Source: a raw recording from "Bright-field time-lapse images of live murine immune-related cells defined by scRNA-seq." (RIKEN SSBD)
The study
The depositors filmed single live mouse cells without labels, then isolated each with an automated cell picker and used single-cell RNA sequencing to assign its type. One set covers three cell lines (T cell, leukemia, hematopoietic progenitor); the other covers primary blood CD4+ T, CD8+ T and B cells.

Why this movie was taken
It is one of many recordings linking a cell's bright-field appearance over time to its sequenced type. This cell was assigned to the hematopoietic progenitor line; the lines were imaged as a mixture (inferred from the file name). Greyscale transmitted light, one focal plane, 20x objective, inverted microscope; brightness is optical contrast and depends on focus, not a reporter. 30 frames, 1 min apart, 0 to 29 min. The field is a 32 x 32 µm crop, enlarged 4x to 0.08 µm per pixel, with fixed contrast and no frames dropped or averaged. The crop appears re-centred on the cell in each frame (inferred), so travel cannot be read and nearby objects may shift. Any other cell in view is of unknown type. No treatment or stimulus is recorded; medium, temperature and substrate are unknown.

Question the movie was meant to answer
No specific question is stated for this cell; what do its shape, outline and internal texture look like over 29 minutes, and do they change?

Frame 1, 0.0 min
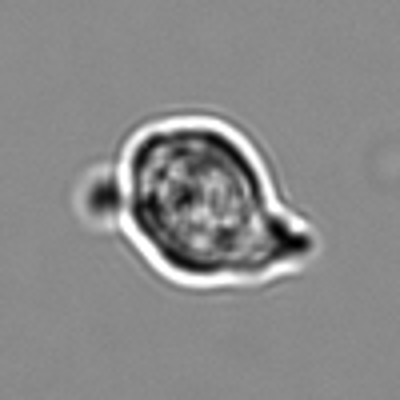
The subject is one living hematopoietic progenitor-line cell, an immature blood cell that grows in suspension and attaches weakly, if at all. A thin actomyosin cortex under its membrane sets its shape. In leukocytes generally, uniform cortical tension rounds the cell, while local actin assembly pushes out protrusions, and myosin contraction can squeeze out blebs or gather the rear into a uropod. The experiment applies no known stimulus, so it probes how far the cell reshapes itself unprompted over 29 minutes, before sequencing gives its identity.

At the start the cell is already polarised. Its body, roughly 11-12 µm across, narrows on one side into a blunt, tapered projection about 3 µm long, which means the cortex is not under even tension. The projection could be a uropod-like tail or an advancing protrusion; one frame cannot show which, and re-centring hides travel. On roughly the opposite side sits a small rounded object, out of focus, which may be a bleb, a second process or an attached particle. The membrane outline is smooth and continuous, so the cell looks intact. The mottled interior probably combines nucleus and organelles, which differ in refractive index, but no nuclear boundary can be assigned with confidence.

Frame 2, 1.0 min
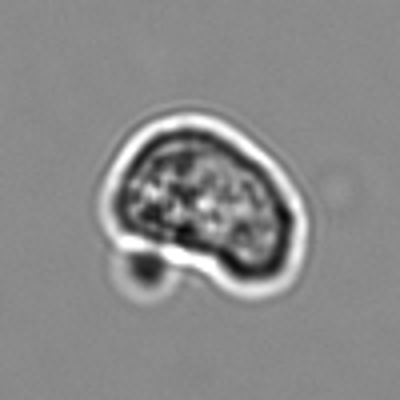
The cell has remodelled its cortex within a minute, so it is actively changing shape without any recorded stimulus. The narrow projection is gone, and on about that side the cell now has a broad, rounded lobe. The cell is bean-shaped, about 14 µm long, with an indentation in its flank between the lobe and the small attached object. Probably cytoplasm pushed into the projection and widened it as actin assembled or the cortex loosened there, while myosin tension held the flank in. Retraction of a tail followed by a new bulge, or the cell rolling, could look the same at one frame per minute.

The small object has shifted around the cell's edge but kept its size and stayed in contact. That weakens the idea of a short-lived bleb, though a persistent process or an adhering particle remains possible. The internal texture has also rearranged, coarser near this object and finer toward the lobe, probably because organelles moved or turned with the body.

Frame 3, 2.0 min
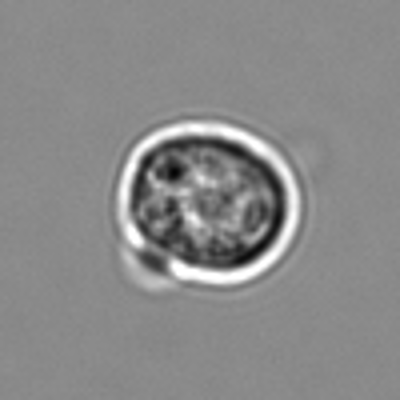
The cell has pulled its lobe back in and rounded up, so the bean shape lasted no more than about a minute or two. The flank indentation has filled out and the body is now a smooth, slightly oval disc about 12 by 11 µm. Probably myosin tension became more even around the cortex and drew cytoplasm out of the lobe, as rounding generally works in weakly attached leukocytes. A turn that shows the bean shape end-on could contribute.

The small object now lies flattened against the cell, less of it protrudes, and the cell's bright rim is interrupted where they meet. This revives the bleb or process idea that I had weakened, since a cell appendage could be retracting, but a particle sliding over or under the edge would look similar. Inside, a compact dark body now stands out near the margin, about a quarter-turn around the cell from the object; it may be a granule, vacuole or organelle cluster that moved or came into focus.

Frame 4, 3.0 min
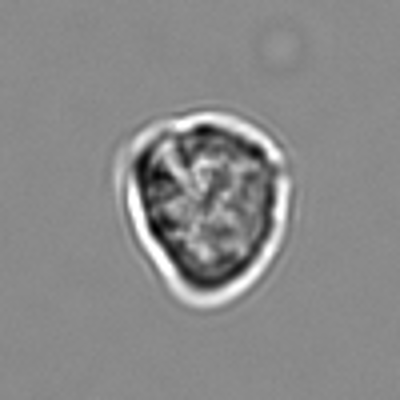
The cell has broken symmetry again, so the rounding at 2 min was a brief pause between shape changes. It is now a blunt wedge, about 13 by 11 µm, with one end tapered and the other broad and angular. The tapered end is smooth, whereas the broad end has shoulders where the bright rim thins or is notched. Probably the cortex is contracting more strongly along the flanks near the taper, while local actin assembly or membrane folding roughens the broad end. That would fit a leukocyte-like front and rear, but without readable travel the direction is a guess.

The small object no longer stands out from the cell. A pale, blurred doubling of the rim at one shoulder of the broad end, about 80° around from its last position, is probably its edge. If so, it was carried or slid over or under the cell, or was largely drawn in, rather than detached. The faint blur away from the cell was already a separate spot at 0-2 min, so it is a drifting particle, not this object. The compact dark body has given way to streaks and dark patches, consistent with organelles being displaced or the cell turning through focus.

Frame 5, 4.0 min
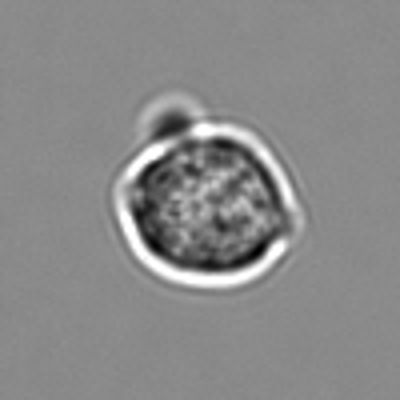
The cell has withdrawn its tapered end within a minute, so the wedge was no more a stable front-rear axis than the earlier shapes. The body is now a wide oval of similar size, its long axis roughly across the former one, with a small pointed corner at one end where the rim fades and a weaker one opposite. Probably cortical contraction drew the taper in while cytoplasm shifted sideways into these corners, although a roll of the cell could also reorient the outline.

A rounded, out-of-focus knob about 4 µm wide now sits at the former broad end, and the rim thins where they meet. It could be a new bleb, since in other cells blebs expand within about 10-30 s (PMC4632591). However, it lies only about 30° from the shoulder with the doubled rim at 3 min, so the earlier object coming back from above or below the body is at least as likely, and permanent detachment is not. The interior has become evenly granular, so the streaks at 3 min were transient, from moving organelles or a changed focal slice.

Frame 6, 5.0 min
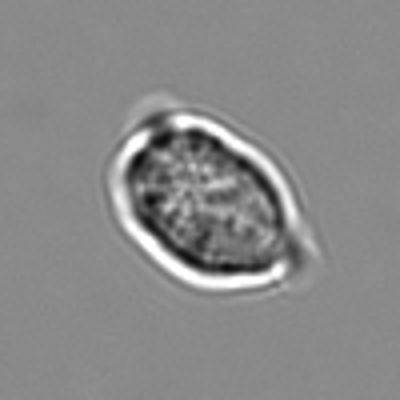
The cell has stretched along the axis joining the knob to the pointed corner and is now an oval about 1.4 times as long as it is wide. The corner has grown into a thin, faint flap with a fine spike, and the rim is still open at its base, so this site has persisted for at least two frames while the rest of the outline changed. Probably flank contraction is narrowing the body while actin extends a thin sheet there, although a tail or fibre left behind by retraction would look similar.

At the opposite end the knob has sunk to a low, pale cap, and the rim is interrupted beneath it. That favours a cell appendage, such as a bleb being drawn back as cortex reforms inside it, over a stuck particle, but a particle or process slipping out of focus remains possible. The interior is streaky again and smoother toward the flap, perhaps because organelles are being displaced as the body elongates.

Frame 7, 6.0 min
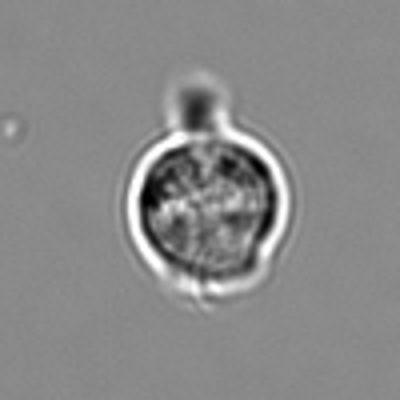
The cell has rounded its body while one pole pushes out a stout knob, so contraction and protrusion are acting in different places at once. The body has shortened to a near-circle about 11-12 µm across, and the low cap seen at 5 min is now a blurred stalk about 4 µm long. The cell's bright rim flares onto its sides, which makes a cell appendage much more likely than a stuck particle. Cortical contraction probably squeezed cytoplasm into it, as in a bleb or a uropod lifted out of focus; an existing process tilting into profile would look similar.

At the opposite pole, the flap has shrunk to short wisps beside a low bulge bounded by a notch in the flank. The two sites still lie roughly opposite each other, which tempers my 4 min doubt about a stable axis. They moved the same way around the body but unequally, the knob by about 25° and the flap site by about 65°, so whole-cell turning can explain only part of the step and the flap site must also have shifted or been remade. Which end leads remains unknown. The interior is coarser and darker toward the knob, perhaps from organelles shifting or a change of focal slice.

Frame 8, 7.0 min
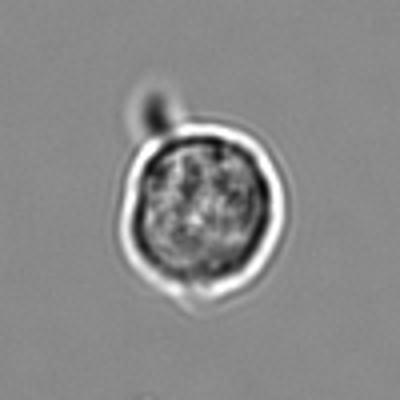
The cell keeps a round body while its two poles go on changing, so contraction is smoothing the flanks without removing either surface structure. The notch and low bulge seen at 6 min are gone, leaving a nearly even oval about 11 µm across. Probably cortical tension evened out and drew the bulge in, although a small roll could hide it.

The knob has become a slimmer, tilted stalk, and the cell's rim has nearly closed beneath it. That fits a process constricting at its neck as cortex reforms, but it also means I made too much of the flared rim at 6 min, since an attached particle is again plausible. The opposite pole still carries a thin, pointed flap where the rim is open. The stalk has shifted about 20° around the edge while the flap hardly moved, so simple in-plane rotation does not explain this step; the stalk probably swung or its base moved.

The dark patches near the stalk have dispersed, from organelle mixing or a new focal slice.

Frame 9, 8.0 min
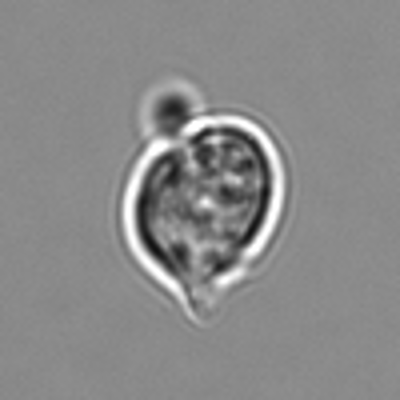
The cell has drawn in its flanks toward the flap and changed from a near-circle to a teardrop about 15 by 11 µm, flap included. Most of the change is in the body, which now funnels into the flap's base, while the flap itself has lengthened by only about 1 µm and gained visible internal texture. Probably myosin contraction near this pole is squeezing cytoplasm into a thin extension that was already there. Actin-driven advance, or a tip held by weak adhesion as the body pulls away, could also produce this taper.

At the opposite pole the stalk has become a rounded knob about 4 µm wide, seated in a new notch between two shoulders. The rim has reopened there, so the near-closure at 7 min did not last. This again favours a process joined to the cell, with local contraction around its neck, though a tilted process or a particle overlapping the edge remains possible.

Dark patches now lie by the flap's base, perhaps organelles carried into the narrowing end.

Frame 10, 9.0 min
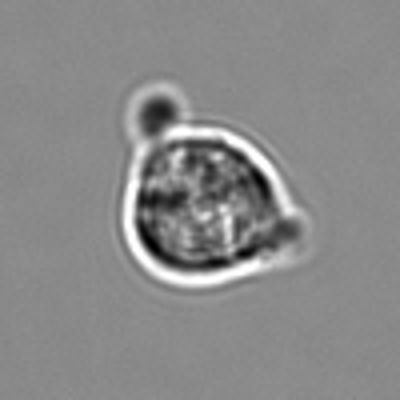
The cell has reorganised one pole while keeping the other. The taper seen at 8 min is gone, its former site is a smooth round margin, and the body now narrows into a blunt corner about 75° around the edge. The knob has barely shifted, so in-plane rotation of a rigid cell cannot explain this. Probably cortical contraction drew the old flap in while weaker tension or actin assembly let cytoplasm bulge at the new site; the flap sliding sideways along the cortex, or an out-of-plane roll, remains possible. The new corner holds a dark, blurred spot and a faint fringe, so it is probably thicker or lies outside the focal plane.

The knob keeps its size, but the notch around it has largely filled and the adjoining flank has straightened, fitting relaxation of local contraction. The two sites can clearly move independently, which extends the unequal shifts seen at 6 min.

The interior is finer, with a new dark band near one flank, perhaps from organelle movement or refocusing.

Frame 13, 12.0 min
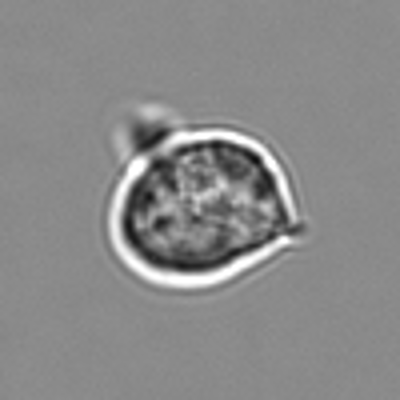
The cell keeps one protrusive pole at the same place for three minutes, its longest-lasting in-focus site since the jump at 9 min, while the shape there keeps cycling. The blunt corner sharpened within a minute into a teardrop tip with a spike about 2 µm long. The body then rounded and the spike gave way to a low, thin-rimmed cap, and now the flanks have drawn in again to a point with a shorter spike. Probably flank contraction rises and relaxes around a lasting weak spot in the cortex, where actin or pressure pushes out thin membrane. A twisting flap, seen edge-on as a spike and face-on as a cap, could contribute, as could a weakly adherent tip. My 9 min guess that this corner was thick now looks less likely than its being out of focus.

The knob has settled closer to the body and become a pale, blurred wedge, either partly withdrawn or tilted out of focus. Its persistence on the cell fits a process but does not rule out a stuck particle.

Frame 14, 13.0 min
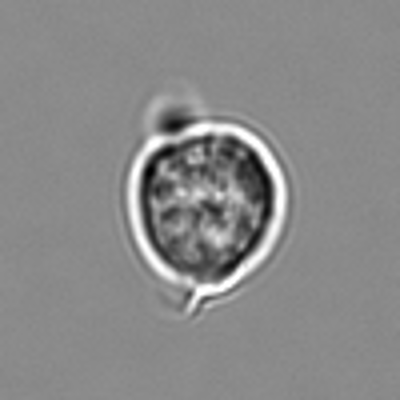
The cell has again lost its pointed pole at one place and shows one at another, while its body rounds. The corner held from 9 to 12 min is now smooth and convex. About 90° around the edge, a sharp spike some 2 µm long stands beside a faint, web-like flap. The knob shifted only 15-20° the same way, so in-plane turning of a rigid cell explains little of this. Probably cortical tension drew in the old tip while actin or pressure extended membrane at the new site. However, the spike has crossed from one side of the knob's antipode to the other, so the body could instead have spun about the knob's axis, carrying the same flap around. Either way, my 12 min idea of a lasting weak spot is weaker.

Beneath the knob the rim has closed over a shallow dent, which fits a narrowed neck out of focus or a particle resting there. The interior's mottling has rearranged, as reshaping or spinning would both produce.

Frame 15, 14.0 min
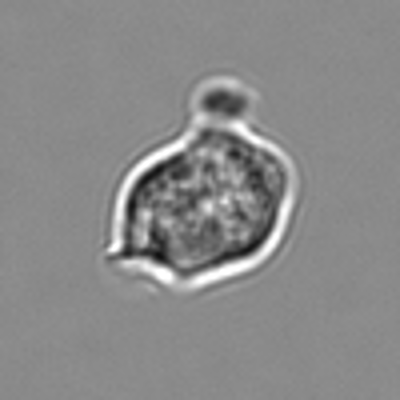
The cell has broken its rounded shape by drawing out both poles at once. Its flanks now sweep concavely into the knob, which has swung into better focus with a dark interior and its own rim, joined to the body's across a short neck. This is the best evidence so far that the knob is a cell process such as a bleb or uropod, and the closed rim at 13 min was probably a matter of tilt. Cortical contraction around the neck would give this shape, though a tightly adhering small cell or particle could pull the membrane similarly.

The spike has given way to a broad corner about 50° around the edge, with a blunt angle left near its old site. Cytoplasm has probably filled the flap beside it, since a pale strip and dark fold now lie within the corner. The knob moved about 30° the same way, so the body may have partly turned, but the added spread and new outline require reshaping or an out-of-plane roll too.

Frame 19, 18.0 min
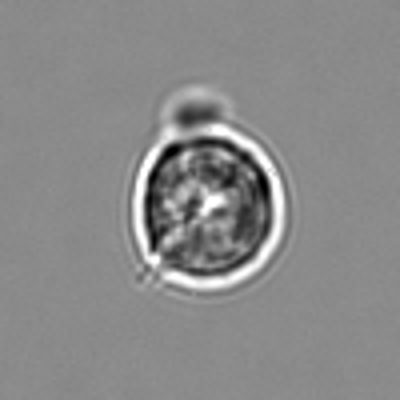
The cell rounds up by 18 min after two more cycles of spreading and narrowing at one pole. It pushed a broad, thin-rimmed lobe from the corner by 15 min, drew it into a spiked taper at 16 min, widened into a low cap at 17 min, and now keeps only a short, beaded tuft. Probably actin or pressure widens the membrane there and cortical contraction then gathers it, leaving the tuft as a retraction remnant. A flap twisting between face-on and edge-on would alternate similarly. The nearly circular, smaller outline with its heavier rim fits an evenly tensed, taller cell, though a focus change could contribute.

This pole stayed in the sector broadly opposite the knob, and both swung one way at 16 min and back at 17 min, by unequal amounts. That suggests whole-cell rocking plus local reshaping, and partly revives the lasting pole I doubted at 13 min.

The knob's concave neck vanished by 16 min, so 14 min was weaker evidence for a process than I claimed. The bright central streak is new, perhaps refocused organelles.

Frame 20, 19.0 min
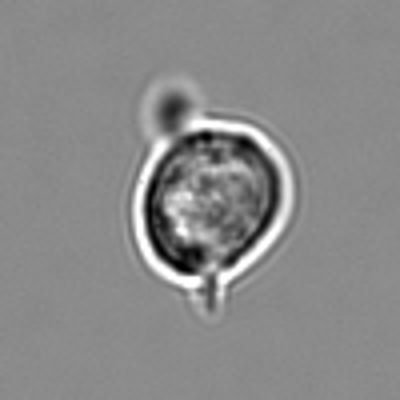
The cell re-extends its protrusive pole instead of settling, so the rounding at 18 min was another pause. A single straight spike about 3 µm long now stands where membrane had shrunk to a short tuft, and one flank has flattened toward its base, giving the body a slight taper. Probably actin bundles or pressure lengthened membrane that had never fully retracted, while cortical tension straightened that flank. This weakens my reading of the tuft as a mere retraction remnant; a flap turning edge-on into focus could look the same.

Both poles moved the same way around the body, the spike by about 40° and the knob by about 15-20°. That again fits partial whole-cell turning plus local reshaping. The knob now stands off as a blurred oval with the rim open beneath it, so its link to the cell stays unresolved.

The bright central streak has gone and a dark patch lies beside the spike's base, from organelle movement, turning or refocusing.

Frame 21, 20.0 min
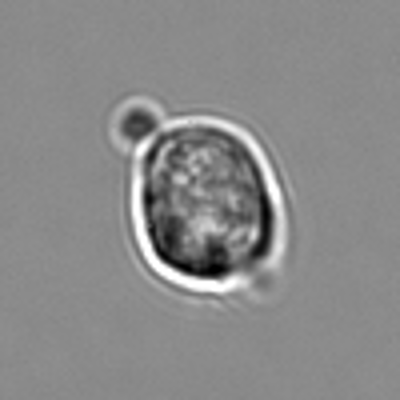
The cell is turning and reshaping together, and it has lost its spike from the focal plane within a minute. A faint, blurred nub now sits about 35-40° around the margin, where the rim is pale and open. The knob moved the same way by nearly 20°, and the dark patch near the old spike base, if it is the same one, moved by about 30°. Contents moving with both poles strengthens the case for whole-cell turning. The unequal angles still require local reshaping or a tilted axis, which could also have carried an intact spike out of focus rather than withdrawn it.

The body has become an oval about 12 by 10 µm, probably because cortical tension narrowed its flanks, although a roll could show a longer profile.

The knob is now a sharper, compact sphere against a flattened margin, with the cell's rim continuous beneath it. That favours an attached particle or vesicle more than 14 min did, though a bleb with a neck hidden above or below focus remains possible.

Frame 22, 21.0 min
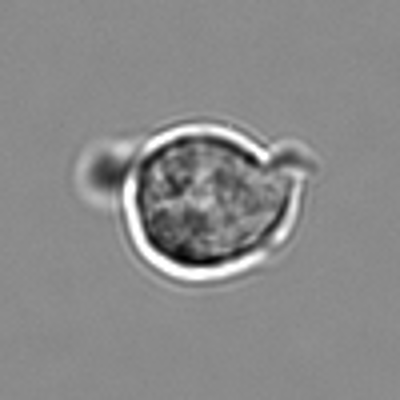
The cell has bulged asymmetrically, pushing a broad lobe out at its protrusive pole while the rest of the body stays smooth. The lobe has a thinner rim and finer texture than the body. It is bounded on one side by a faint break in the rim, near the old nub's site, and on the other by a sharp notch with a curved flap about 3-4 µm long. Probably cytoplasm flowed into a patch of weakened cortex while contraction or membrane folding pinched the notch. A flap tilting into focus as the body rolled could look similar.

If the flap is the former nub, it moved about 80° around the margin, against about 35° the same way for the knob. Turning may contribute, but it cannot explain both as one rigid in-plane rotation. Alternatively, the flap is new and the nub became the lobe's far edge.

The knob is blurred again, with the rim thinned at its contact, so the particle-like sphere at 20 min was not decisive. The dark patch can no longer be followed, leaving turning of the contents untested here.

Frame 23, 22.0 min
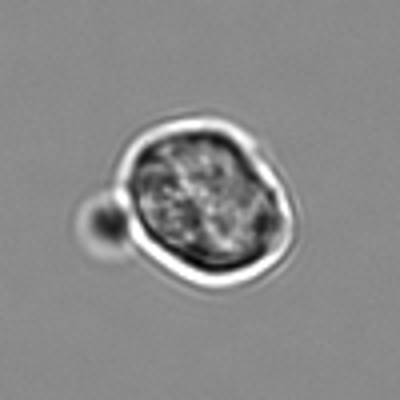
The cell has drawn its lobe back into the body within a minute, so the bulge at 21 min was another short-lived excursion. The flap has left the focal plane and the notch has almost filled, leaving a blunt, slightly angular oval with a small step in the rim near the old notch. The margin beyond that step still has a thinner rim, so the protrusive pole has probably been flattened rather than erased. Probably cortical tension rose there and pushed cytoplasm back, while the flap folded against the surface. A roll carrying the flap above or below focus could look similar.

The knob moved about 25-30° around the body, and the step, if it marks the notch, moved about 15° the same way. That fits partial turning plus local reshaping. The knob is again compact and dark, with the rim only narrowly thinned at its contact, so its link stays unresolved.

A new dark patch lies inside the former lobe, perhaps organelles that entered it, or the folded flap seen through the cell.

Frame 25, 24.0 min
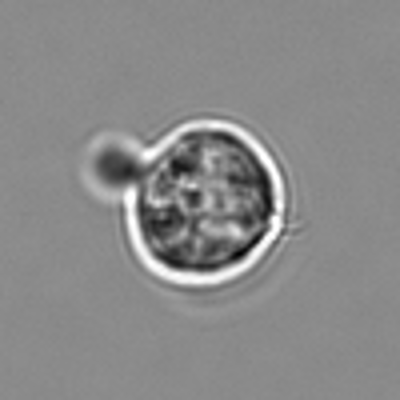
The cell first turns, then rounds up its thick body while a thin sheet spreads beside its protrusive pole. From 22 to 23 min, the knob and the thin-rimmed notch moved the same way around the body, by about 40° and 30°, so whole-cell turning probably explains much of that step. The low lobe came round with the notch and bulged again, so the withdrawal I described at 22 min was incomplete.

By 24 min the lobe has gone, the body is about 1 µm shorter, and a short, sharp tuft stands at a small corner, about 30° further on although the knob barely moved. Probably cortical contraction pushed cytoplasm back and gathered membrane there. A faint fringe seen along one flank at 23 min is now a pale crescent reaching about 2.5-3 µm beyond the rim along roughly a quarter of the margin, next to the tuft. It is probably a thin lamella or membrane veil, in or out of the focal plane, so the rounding is of the body and not of the whole cell.

The knob has enlarged and blurred, with one flank drawn concavely toward it and a dark neck crossing the open rim. This favours a cell process. A uropod-like one fits better than a single bleb, since blebs in other cells usually retract within 1-2 min (PMC4632591); overlap remains possible.

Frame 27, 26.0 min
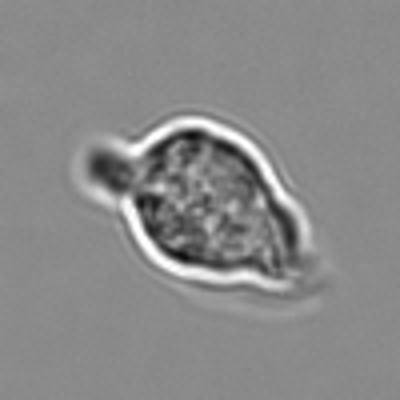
The cell stretches out along the axis between its two poles, reversing the rounding seen at 24 min, and its thin sheet extends with it. By 25 min the tuft's corner has grown into a sharp point, with the knob close against the opposite side. The rim has also thinned at a second spot along the adjoining flank, and the pale sheet spans the margin between that spot and the point. By 26 min the body is about 16 by 11 µm, and the point has given way to a broad lobe ending in a faint flap, about 15-20° further around. The sheet now runs along this flank out toward the lobe's tip, up to about 3 µm beyond the rim. Probably flank contraction drives cytoplasm toward both ends while actin spreads the thin membrane and pressure widens the lobe; a fold of membrane twisting face-on could contribute. A smooth strip along the other side of the lobe lies beyond fine lines bordering the granular interior, perhaps old cortex or folded membrane.

The knob has lengthened to a short stalk, with the rim curving onto both sides and texture reaching into its open base. This strongly favours a cell process, although overlap remains possible. A uropod-like tail opposite a leading lobe and sheet would fit, but travel is unreadable.

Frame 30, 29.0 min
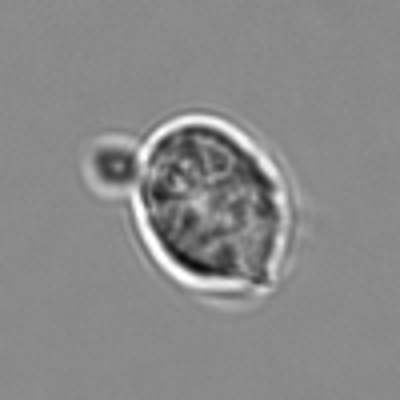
The cell runs one more contraction and re-extension cycle at its protrusive pole and ends the recording still changing shape. By 27 min the broad lobe had collapsed into a short stub with dark folds at its base, and the body had rounded to about 12 µm. The thin sheet had shifted mainly to the pole's other flank. By 28 min the body had widened toward that pole again, with pale sheet on both flanks and a spike between, together spanning nearly a third of the margin. At 29 min the sheet has drawn in to narrow fringes and the cell is a teardrop about 15 by 11 µm, with a thin rim along one side of its sharp corner. Probably cortical tension gathers the lobe, while actin keeps remaking thin membrane around it; a veil tilting through focus could contribute.

Both poles stayed within about 20°, so in-plane turning explains little of this cycle; twisting about their shared axis remains possible. This supports a lasting protrusive pole.

The knob has changed from a stalk to a compact sphere, but the cell's rim stays broken where they meet, and a dark neck still joined them at 27 min. This still favours a deformable cell process, probably uropod-like. An attached vesicle or particle overlapping the edge cannot be excluded.

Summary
This hematopoietic progenitor-line cell kept reshaping itself for 29 minutes without a recorded stimulus. In leukocytes generally, cortical myosin tension rounds the cell, while actin assembly or pressure pushes membrane out; that balance probably drove the cycles here, though no molecules were labelled. The cell began with a tapered projection (0 min), became bean-shaped (1 min), rounded (2 min), formed a wedge (3 min) and stretched into an oval with a thin flap (5 min). One pole then alternated between broad lobes or flaps (15, 21, 26 min) and narrow spikes, tufts or stubs (12, 16, 19, 24, 27 min). From 23 to 28 min a faint thin sheet also spread up to about 3 µm beyond the rim beside this pole, then narrowed by 29 min. The body rounded repeatedly (7, 18, 24, 27 min) but never stayed round beyond a minute or two, and ended as a teardrop (29 min). From 4 min on, a knob always lay broadly opposite the protrusive pole, more than 120° around the body. It is more likely a cell process than a stuck particle, but this is not settled. Some steps, notably 20 and 22-23 min, also fit whole-cell turning. The outline stayed intact, with no division or lysis.

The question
The movie answers this partly. Shape clearly changes: the cell has a roughly 11-12 µm body that shifts within a minute between near-round (2, 7, 18 min), oval (5, 20 min) and teardrop (8, 12, 29 min), reaching about 16 µm long at 26 min. Its outline is mostly smooth, with the rim thinned or open at the protrusive pole and often at the knob, and a thin veil outside it late on. The interior is always mottled, but its patches and streaks rearrange between frames; no nucleus can be assigned. Because turning and focus also alter texture and outline, the share due to true remodelling is uncertain. One cell cannot show whether these features distinguish its sequenced type, and travel is unreadable.

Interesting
1. The protrusive pole repeatedly returns after rounding, always broadly opposite the knob from 4 min on, and it is where the thin sheet appears. This could mean lasting polarity, with a lobe and lamella leading and a uropod-like tail behind, as cultured human CD34+ progenitors form an actin-rich leading edge and a uropod (PMC2794375). Confidence is high for the recurrence, low to moderate for front-rear identity. Test with uncropped tracking plus live actin and myosin reporters.

2. The knob persists but alternates between a stalk or necked shape with an open rim (6, 24, 26, 27 min) and a sphere; the rim beneath it is mostly closed at 20 min but open at 29 min. A single bleb is unlikely, since blebs in other cells usually retract within 1-2 min (PMC4632591). A uropod-like process fits its changing shape and open neck best; an attached vesicle, particle or small cell remains possible. Confidence is moderate for a process. Test with a membrane dye, z-stacks and photobleaching of a cytosolic dye, to see whether contents exchange.

3. Lobes often collapse into spikes or tufts within a minute or two (15-16, 23-24, 26-27 min). This could be contraction gathering excess membrane, or a flap twisting edge-on. I am fairly sure of the pattern, unsure of the cause. Test with fast 3D imaging, with and without myosin or Arp2/3 inhibition.

